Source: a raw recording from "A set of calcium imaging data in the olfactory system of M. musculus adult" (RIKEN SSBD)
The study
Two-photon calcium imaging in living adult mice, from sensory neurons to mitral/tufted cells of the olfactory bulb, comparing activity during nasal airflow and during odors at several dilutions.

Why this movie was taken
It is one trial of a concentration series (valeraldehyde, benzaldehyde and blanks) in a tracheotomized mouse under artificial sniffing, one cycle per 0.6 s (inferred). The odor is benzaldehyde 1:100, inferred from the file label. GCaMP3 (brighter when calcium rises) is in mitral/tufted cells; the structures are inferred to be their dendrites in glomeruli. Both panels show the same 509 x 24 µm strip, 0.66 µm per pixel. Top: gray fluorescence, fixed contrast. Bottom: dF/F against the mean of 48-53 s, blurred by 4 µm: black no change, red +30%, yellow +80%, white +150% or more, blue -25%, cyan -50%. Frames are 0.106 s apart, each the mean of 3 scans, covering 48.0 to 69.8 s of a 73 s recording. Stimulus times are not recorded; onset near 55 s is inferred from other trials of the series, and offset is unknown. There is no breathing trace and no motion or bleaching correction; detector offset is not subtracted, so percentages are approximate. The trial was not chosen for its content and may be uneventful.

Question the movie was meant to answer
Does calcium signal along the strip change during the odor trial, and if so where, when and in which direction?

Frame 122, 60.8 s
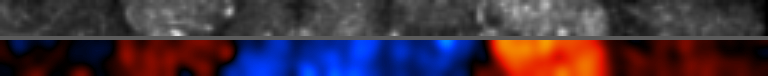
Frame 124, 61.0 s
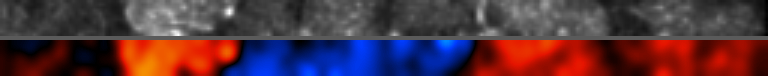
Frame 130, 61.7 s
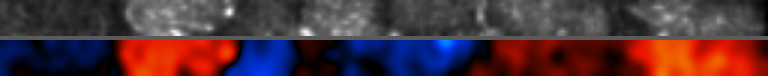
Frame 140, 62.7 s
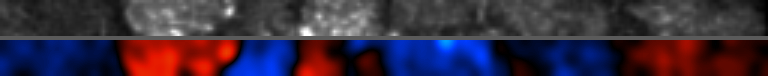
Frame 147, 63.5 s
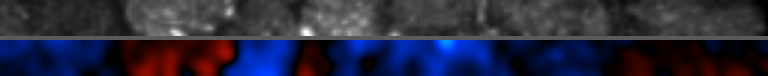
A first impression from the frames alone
A coordinated state switch near 61.2-61.4 s shifts the outer glomerulus's burst phase and releases the central one. Seen: the outer glomerulus fires at 61.0 s and again at 61.3-61.4 s, only about 0.3 s later and larger (about 60%, then 65-80% at 61.9 s), then resumes 0.6 s spacing. In the same window the central glomerulus leaves suppression, the late one collapses and the glomerulus beyond it jumps. Inference: odor offset near 61.2 s. The outer enlargement suggests that ongoing odor was holding this glomerulus back as well as driving it, so removal unmasks a rebound at another sniff phase.

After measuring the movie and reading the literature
Two glomeruli regain no-odor timing after benzaldehyde
In one mouse, about six seconds after benzaldehyde began to act, one glomerulus that had been bursting about 0.2 s early in each artificial sniff and a neighbor that had been late both went back to nearly their pre-odor timing, in three of three benzaldehyde trials, the first with a brief boost in strength.

Two limits come first. No valve or airflow trace exists and odor duration was never varied, so offset is inferred. And this is one mouse with one trial per dose.

Under artificial sniffing, mitral/tufted dendrites in a glomerulus brighten once per 0.598 s cycle even without odor, at phases that stay stable in the blank. Against that clock the reader's observation holds. In benzaldehyde 1:100 the outer glomerulus bursts at 60.43 s, weakly at 61.0 s, strongly at 61.34 s, then every 0.6 s. At the same moment 5 of 7 glomeruli depart from their previous cycles; the other two stay suppressed.

The interval from onset to switch is 6.03, 6.03, 6.14 and 6.03 s in the four odor trials, which fits a fixed odor pulse. The blank shows a much weaker change at 61.55 s, in 2 of 7 glomeruli and downward, so a small flow change may accompany the valve. A device reset is unlikely, since the pre-odor rhythm still predicts the outer bursts afterwards to within about 0.1 s.

This alters the interpretation. The outer glomerulus does not rebound at a novel phase. In odor it was early by 205, 234 and 195 ms at 1:100, 1:300 and 1:900, and afterwards it lies 42-53 ms from its pre-odor phase, 3 of 3 trials. The central glomerulus, late by 204, 126 and 73 ms, returns likewise, 3 of 3. A simulation with the movie's averaging and no jump gives 18 ms at most. But this is not general: the glomerulus beyond (0 of 3) and columns 0-110 (0 of 2) do not regain their phase early on, and one early responder reappears at 1:900 nearly in antiphase.

The enlargement is more than calcium summation. With decay times of 0.3-1.2 s, corrected drive in the first cycle after the switch exceeds the last odor cycles in the outer and beyond glomeruli in 3 of 3 benzaldehyde trials, and not in the blank. Valeraldehyde shows a switch but no outer phase jump. That odor restrained the outer glomerulus as well as drove it is therefore reasonable, but the cause is untested.

Odor-evoked phase advance of mitral cells is established (PMC7378796), as are decrement and OFF responses (PMC6397952; PMC3578271). What is left is a joint description in two glomeruli. The probable source, Iwata et al. 2017, known here only through citations, could not be read and probably plots this series.

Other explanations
1. Response at fixed delay from onset, not offset (about 7%): untestable here. Against: changes of both signs at once in 5 of 7 glomeruli, the same interval for another odor, and a weak change in the blank at about the same time.
2. Valve or flow step (about 5% as main cause, more as a contributor): for: the blank's central oscillation is enlarged from about 56 to 61.5 s and ends with a weak detected change. Against: a third of the size or less, falling not rising, no phase jump in the blank.
3. Sniff device reset (about 3%): pre-odor clock predicts later peaks within about 0.1 s; outer and central move in opposite directions. The 30-60 ms common lag leaves room for a small flow or clock effect.
4. Calcium summation alone (about 5%): the decay-corrected drive still rises in outer and 'beyond' in 3 of 3.
5. Falling residual odor crossing a more effective concentration (about 15% for the off-response): 'beyond' and outer were not excited on average late in odor at 1:300 and 1:900, but adaptation and lower concentrations are not excluded.
6. Motion or focus (under 2%): sharp borders, opposite signs, sub-pixel shift.

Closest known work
Nearest: PMC7378796 (passages opened): odor-evoked phase shift in putative mitral cells; states that mitral cells use phase advance during excitatory responses, citing Fukunaga 2012 and Igarashi 2012. Same: earlier activity in the cycle during odor. Differs: here followed through offset, and present in a glomerulus with mean at or below baseline at 1:300 and 1:900.
PMC6397952 (passages opened): some mitral/tufted cells respond to concentration decrements between sniffs. Same: off-type excitation. Differs: units, concentration steps; no phase return in the passages read.
PMC3578271 (passages opened): juxtaglomerular OFF calcium responses, proven by varying duration. Differs: cell class; that test is missing here.
PMC3610170 (passages opened): M/T GCaMP2 in glomeruli; offset can look like a response through sniff bursts. Differs: artificial sniffing here.
PMC12506969 (passages opened): cites the probable source only.
PMC6597857 (passages opened): mentions small transients just after odor under artificial inhalation, excluded from its analysis.
PMC3432043 (passages opened): odor modifies respiration-locked slow oscillations in M/T cells.
Left as new: only the joint description of phase return and off-response in the same glomerulus across three doses, in one mouse.

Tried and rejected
My first draft said that each glomerulus returns to its own phase and that the blank shows no change; both were too wide and are narrowed. Rejected: device reset, motion, repeated or saturated frames, patchy origin within the glomerulus, calcium summation alone, 3-scan averaging as source of the phase jump (simulation), fixed absolute switch time, rebound at a new sniff phase for outer. A single-period fit to the whole Bz100 trial failed (R2 0.21) because phases change. Not runnable: varied duration, airflow trace, more animals, reading the source paper. PMC6596515 was not in the collection.

